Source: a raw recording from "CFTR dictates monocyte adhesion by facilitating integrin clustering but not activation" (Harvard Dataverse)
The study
The authors examine how the chloride channel CFTR, mutated in cystic fibrosis, bears on integrin-dependent adhesion of monocytes. Flow-chamber recordings were made on three days, with or without the chemokine CCL2 and with 0, 10 or 50 uM CFTR inhibitor.

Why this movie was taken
It is one of many fields recorded to compare monocyte behaviour under flow between treatments. 'Adherence' names the assay, not what each cell does. Here CCL2 is present and cells were treated with 10 uM CFTR inhibitor (compound and timing not recorded); no addition during the movie is recorded. The paper describes a P-selectin and ICAM-1 coating. Monocyte source, shear stress and time since perfusion began are unknown. Greyscale is transmitted light with DIC-like relief; nothing is fluorescent, so integrins cannot be seen. Dark bands at top or bottom appear to be channel walls. Flow runs right to left (inferred from motion). Single view, 512 x 512 px, about 0.97 um per pixel (inferred); 30 raw frames, 0.1 s apart (inferred), 0 to 2.9 s, without registration or shading correction. The short excerpt cannot show long-term arrest.

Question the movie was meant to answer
How do individual monocytes in this field behave under flow during the recording, and do they differ from one another?

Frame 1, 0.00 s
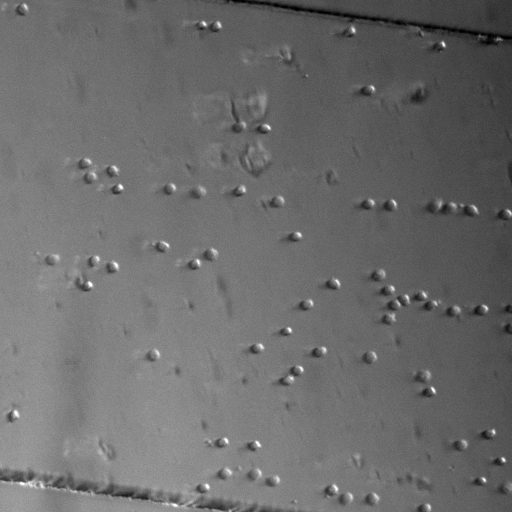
Monocytes are being tested for how well they hold onto a coated surface while flow drags on them. In other flow systems, PSGL-1 on the monocyte forms brief, load-bearing bonds with P-selectin, so the cell slows and rolls. CCL2 acting through CCR2, a Gi-coupled receptor, then triggers inside-out signalling through talin and kindlin that raises the affinity of β2 integrins (LFA-1, Mac-1) for ICAM-1, and bonds that outlast the drag stop the cell. The experiment asks whether blocking CFTR, which conducts chloride and bicarbonate, disturbs that integrin step; here CCL2 is present with 10 µM inhibitor.

Several dozen monocytes already lie along the channel between its walls. Most are compact and rounded, about 12 µm across, with no obvious broad spreading, so they probably have not flattened into firm, late adhesion. Rounding fits rolling, recent arrest or mere passage near the wall, and one frame cannot separate these. Many cells sit in pairs or in rows roughly along the flow, which may reflect capture of passing cells by bound ones, a local patch of ligand, or chance. A faint wisp lies downstream of many cells, but at much the same distance each time, about 13–18 µm, which suggests an optical copy of the cell rather than drawn-out membrane. Displacement over the coming frames will show which cells are held.

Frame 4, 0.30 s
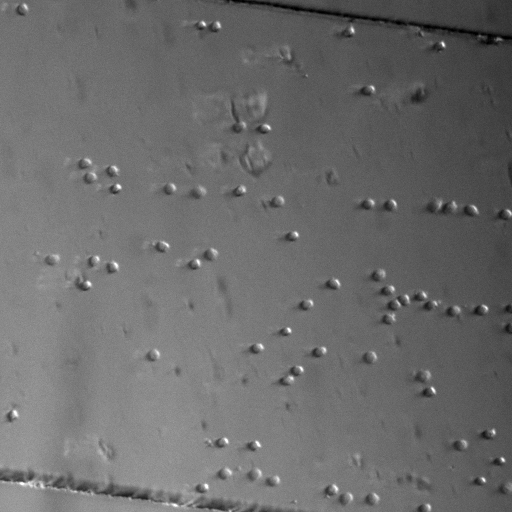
Most monocytes are held against the flow, while a few creep downstream, so the field already contains cells in different states. The majority, including those in rows and most pairs, shift by less than 0.1 µm over 0.3 s, so they are bound rather than drifting past. A lone cell in mid-channel advances about 2.5 µm, most of it in the first 0.1 s. The most upstream member of a four-cell cluster moves nearly 2 µm, and another cell beside a patch of surface residue about 1 µm. A small particle, perhaps a platelet or debris, hops about 7 µm onto the top of a cell in an upstream row; the row does not budge, so its bonds tolerate the bump.

These averages, about 3 to 9 µm/s, are far below what an unattached cell near the wall would usually reach under typical assay flow. The movers are therefore probably rolling or slipping on selectin bonds that break upstream and re-form ahead. The held cells may have integrin-mediated arrest, which would mean the inhibitor has not abolished it in every cell, but a pause on selectin bonds looks identical over so short a time.

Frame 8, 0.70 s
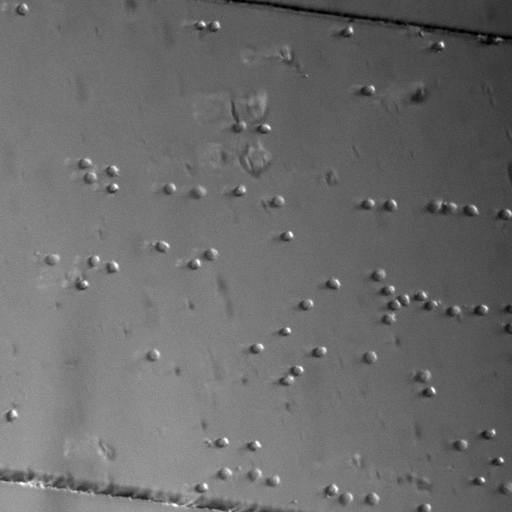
The moving monocytes are travelling in different ways, which points to differences in how each is bonded. The lone mid-channel cell nearly stalls for about 0.2 s, then speeds up, covering most of its roughly 5 µm in the second half and about 3 µm in the final 0.1 s. Having slowed and then moved again, it was not firmly arrested. This stop-and-go pattern suits a few P-selectin–PSGL-1 bonds: they hold, the load-bearing ones fail at the upstream edge, and the cell lurches until new bonds catch it.

The upstream cluster member and the cell beside the residue each advance about 3 µm, more evenly, perhaps because more bonds share the load.

Most other monocytes stay put, but several near the walls creep by about 0.7–1.4 µm, which is real slipping because the held cells shift by less than 0.1 µm. The small particle rolls off its cell into the gap before the next one, and the row again holds. Close neighbours include both movers and held cells, so differences in drag alone are an unlikely explanation; receptor number, integrin activation or local ligand could contribute.

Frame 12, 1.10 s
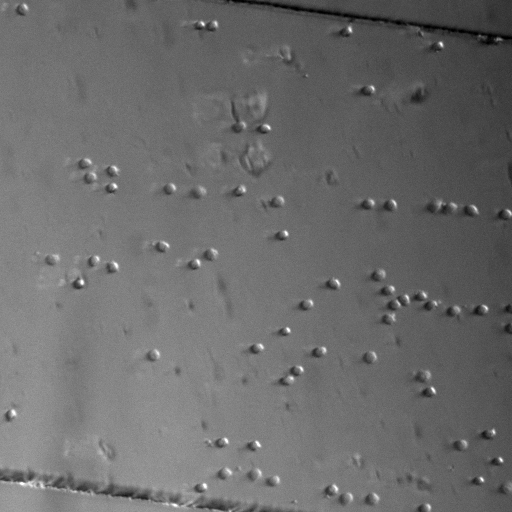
The lone mid-channel monocyte repeats its stop-and-go cycle. It nearly stalls until 0.8 s, then gathers speed over the next 0.2 s, moving about 1 µm and then 2.5 µm, and slows again, for a total of roughly 5 µm. A second braking after a lurch supports a few short-lived bonds that fail together and are replaced, probably P-selectin–PSGL-1, rather than progressive integrin arrest.

The cell beside the surface residue instead advances about 4 µm in fairly even steps, slightly faster than before, as expected if more bonds turn over continuously.

A slower group is now clearer. Several monocytes near the walls creep about 0.5–1.2 µm downstream. Both cells of a pair near the upper wall move too, and the upstream one, at nearly 2 µm, gains on its partner, which covers under 1 µm. The mobile cell of the four-cell cluster brakes, covering only about 1 µm against 3 µm before, so it may be gathering bonds.

Most other cells, including those in the long rows, hold position beside these movers. Their bonds resist the same general flow, but integrin engagement remains unproven.

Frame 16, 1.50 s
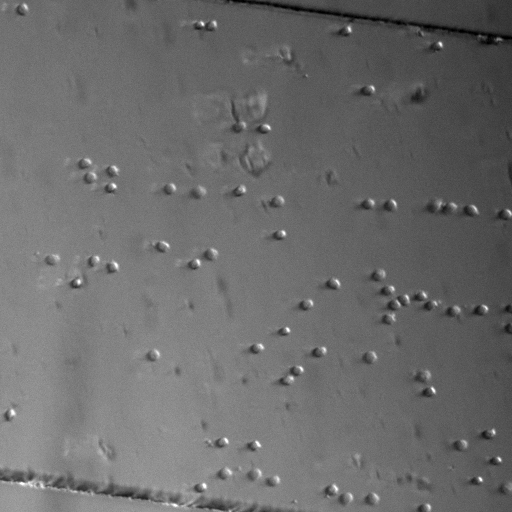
Both of the faster monocytes are slower on average but neither has stopped, and the lone one is already picking up again. The lone mid-channel cell advances only about 3 µm over 0.4 s: it nearly pauses until 1.3 s, then moves about 0.8 and 1.2 µm in the next two tenths, without a sudden lurch. A few selectin bonds probably held it briefly and are now yielding. The cell beside the surface residue also covers about 3 µm, down from roughly 4 µm, halving its pace by the end, which suggests more bonds now share its drag. The lone cell's change of style, from lurch to gradual restart, suggests shifting bond numbers rather than a fixed cell type.

The slowing could be the first sign of integrins engaging ICAM-1, but denser local P-selectin would also fit, and the lone cell has braked and restarted before.

Near the lower wall, two neighbouring monocytes slip about 1 and 1.5 µm, and another farther downstream about 1 µm; they may be held by more or longer-lived bonds. The long rows and most clustered cells stay put, consistent with stable bonding under inhibitor, though without an untreated field CFTR's contribution cannot be judged.

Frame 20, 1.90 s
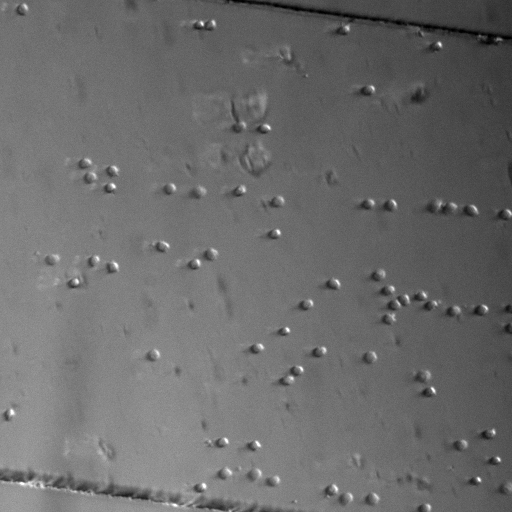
The lone mid-channel monocyte has not arrested: the slowing seen before 1.5 s ends in another lurch. It moves about 1 µm, jumps roughly 2.5 µm between 1.6 and 1.7 s, then slows again, covering about 5 µm in all. This third stop-and-go cycle weakens the idea that its slowing marked integrin engagement, and fits better with a few selectin bonds giving way and being replaced.

The cell beside the residue moves differently, advancing a little over 2 µm without a clear lurch, slightly less than before. It may be gathering bonds, but it is still slipping. The two movers' styles have therefore separated again. A monocyte beside the upper wall also travels about 2 µm, most of it by 1.8 s before it slows, so the slower group shades into the faster one.

The nearby pair creeps by less than 1 µm, while two cells near the lower wall slip about 1 and 1.6 µm. The long rows and most clusters stay put. Their holding remains consistent with arrest, but cannot identify the bonds or show what CFTR contributes.

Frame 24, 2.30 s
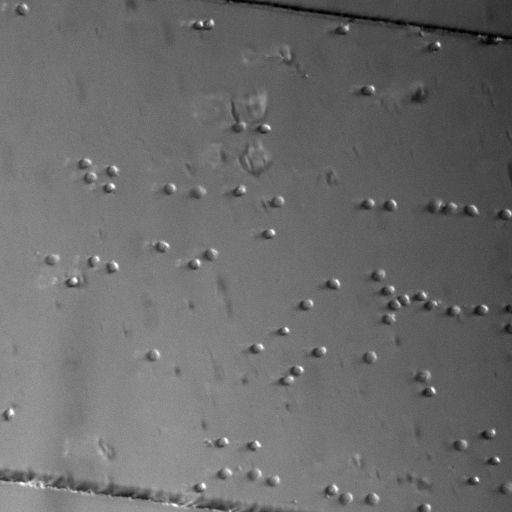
The lone mid-channel monocyte is still rolling, but now more steadily. It advances about 1.7, 1.3, 0.8 and 1.7 µm in successive tenths of a second, roughly 5.5 µm in all, without a near-stall or a sudden lurch. Bonds are probably failing and re-forming in smaller, more frequent steps, as if the load were spread over a few more of them. Its average speed is little changed since the start of the recording, so repeated replacement, probably of P-selectin–PSGL-1, has not progressed to arrest.

The cell beside the residue advances only about 2 µm, continuing a decline from roughly 4 µm over an equal interval. This monocyte is the better candidate for accumulating bonds, possibly including β2 integrin–ICAM-1, although sticky residue or denser selectin could slow it too.

The slower group still slips: one cell near the lower wall moves about 2 µm, while the upstream member of the upper pair gains slightly on its partner. The long rows and most clustered cells hold, so these behaviours continue to coexist under one treatment.

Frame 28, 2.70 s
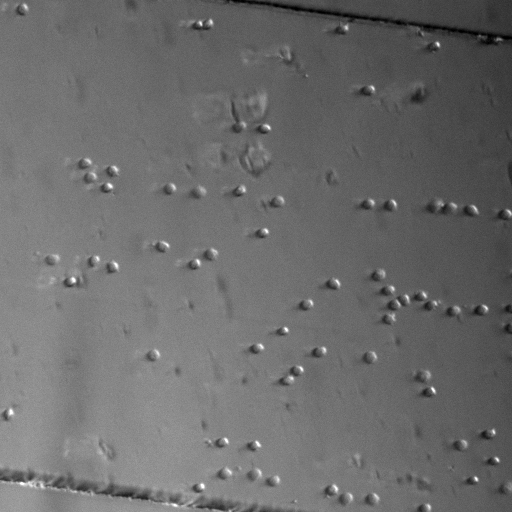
The lone mid-channel monocyte is rolling as fast as at any time so far, so it shows no sign of arresting. It creeps about 1 µm, lurches roughly 3 µm between 2.4 and 2.5 s, moves nearly 2 µm more while slowing, and covers about 6 µm. The smaller, more frequent steps seen earlier were therefore not a lasting shift towards firmer binding. Bonds are probably still too few or too short-lived to hold when the loaded ones fail.

The cell beside the residue moves about 2 µm, much as before, so its decline has levelled off into slow slipping. That weakens the case that it was steadily gaining integrin bonds.

The mobile member of the four-cell cluster breaks loose after more than a second of slow creep: it moves about 2.5 µm, with 1.4 µm in the last 0.1 s, while its three neighbours hold. The bonds that slowed it were not a lasting arrest, and again cells or patches of ligand must differ. Most slow cells near the lower wall and the upper pair creep by about 1 µm or less, although one beside that wall also speeds up at the end; the long rows remain held.

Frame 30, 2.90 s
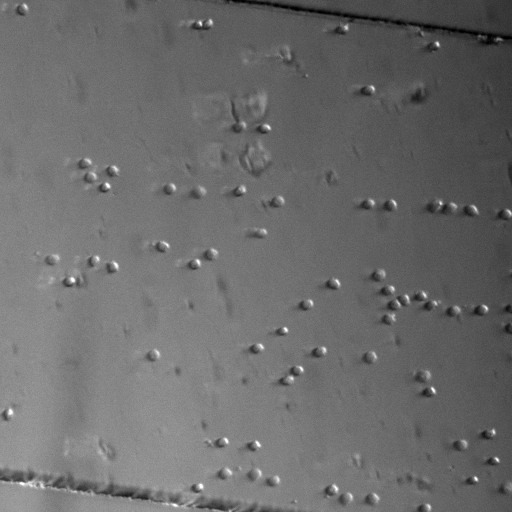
At least three behaviours now coexist under the same treatment: held, slipping, and one abrupt release. The lone stop-and-go monocyte moves about 1 µm by 2.8 s, its usual pace. By 2.9 s its image is faint and drawn out about 8 µm downstream, while its upstream end remains near the old position. About half of its contrast still sits near the old place and the rest is spread ahead, as expected for motion blur from a cell that waited and was then let go during the exposure. It would have moved faster than about 80 µm/s, far above its earlier 3 µm lurches; real stretching on a tether is less likely but possible. Its few load-bearing selectin bonds probably failed together. The recording ends before showing whether new bonds catch it.

The mobile member of the four-cell cluster slips another 2 µm, a monocyte at the lower wall just over 1 µm, and the cell beside the residue about 1 µm. Most others, including the long rows, remain held throughout, compatible with integrin arrest under inhibitor. But 2.9 s without an untreated comparison cannot establish that, or CFTR's role.

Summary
Monocytes under flow are held by two bond systems. P-selectin binds PSGL-1 briefly, letting cells roll; CCL2 raises β2-integrin affinity for ICAM-1, which can stop them. This comes from other work, because no bond is visible here.

Across 0–2.9 s, 53 of 65 tracked monocytes, including the long mid-channel rows, stayed within 0.5 µm of their starting places, nearly all within 0.1 µm. Twelve slipped downstream. The lone mid-channel cell travelled about 25 µm by 2.3 s and over 30 µm by 2.7 s, alternating near-pauses with lurches of about 3 µm, probably as a few selectin bonds failed and re-formed. It nearly paused at 1.1–1.3 s but restarted, rolled more steadily around 2.0–2.3 s, and at 2.9 s its image was drawn out, most likely by a fast release. The cell beside the residue slid about 17 µm more evenly. The upstream member of the four-cell cluster moved about 13 µm: it braked to a slow creep from about 0.9 to 2.3 s, then broke loose. Others, mainly near the walls, crept about 4–8 µm. None of the followed movers clearly arrested.

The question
Yes, individual monocytes differ, and the movie shows this clearly for its 2.9 s. Comparing 0.00 with 2.30 s separates held cells, slow slippers and the fast stop-and-go roller; 0.70 and 1.50 s show that the differences persist, and 2.90 s shows the probable release. Held and moving cells lie side by side in the four-cell cluster, so uneven flow alone is an unlikely cause.

Other fields of the same day help explain the behaviour. In two fields without CCL2 or inhibitor, under a tenth of cells held still and nearly all crept several micrometres; in two with CCL2 alone, about 90–95% held. Holding here (about 80%) therefore probably depends largely on CCL2, as integrin arrest would, rather than on residue or a selectin pause. A second field with CCL2 and inhibitor held only about 40%. Fields under one treatment vary so much, and differ so much in cell density, that these few cannot show whether CFTR inhibition changed the proportions. Flow may also have differed.

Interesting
1. The slippers look smaller and more compact than the held cells: about 7.5 against 9.3 µm between their bright and dark edges. Some small cells also hold. They could be less flattened, or a subset with fewer adhesion receptors. Moderate confidence in the difference, as focus affects apparent size; low in the cause. Measure size against speed across many fields, with CD14/CD16 labelling and footprint imaging by interference reflection.

2. The upper pair closes from about 14.5 to 11 µm between centres by 2.9 s, as the upstream cell moves farther and seems to reach its partner. Sure of the approach; the cause is unknown. Unequal bonds, cell–cell adhesion through L-selectin, or altered local flow could contribute. Track many pairs with and without L-selectin blockade.

3. A particle a few micrometres across hops over held cells of an upstream row, pausing on one, in the gap, and by 2.9 s on the next, while the cells stay put. It could be a platelet binding through P-selectin and PSGL-1, or debris. Low confidence in its identity. Stain for CD41. The faint wisps downstream of cells, by contrast, are probably optical: they keep much the same distance, about 13–18 µm, from held and moving cells and travel with the movers. The "slings" thrown forward by rolling neutrophils (PMC4928115) need not do so.

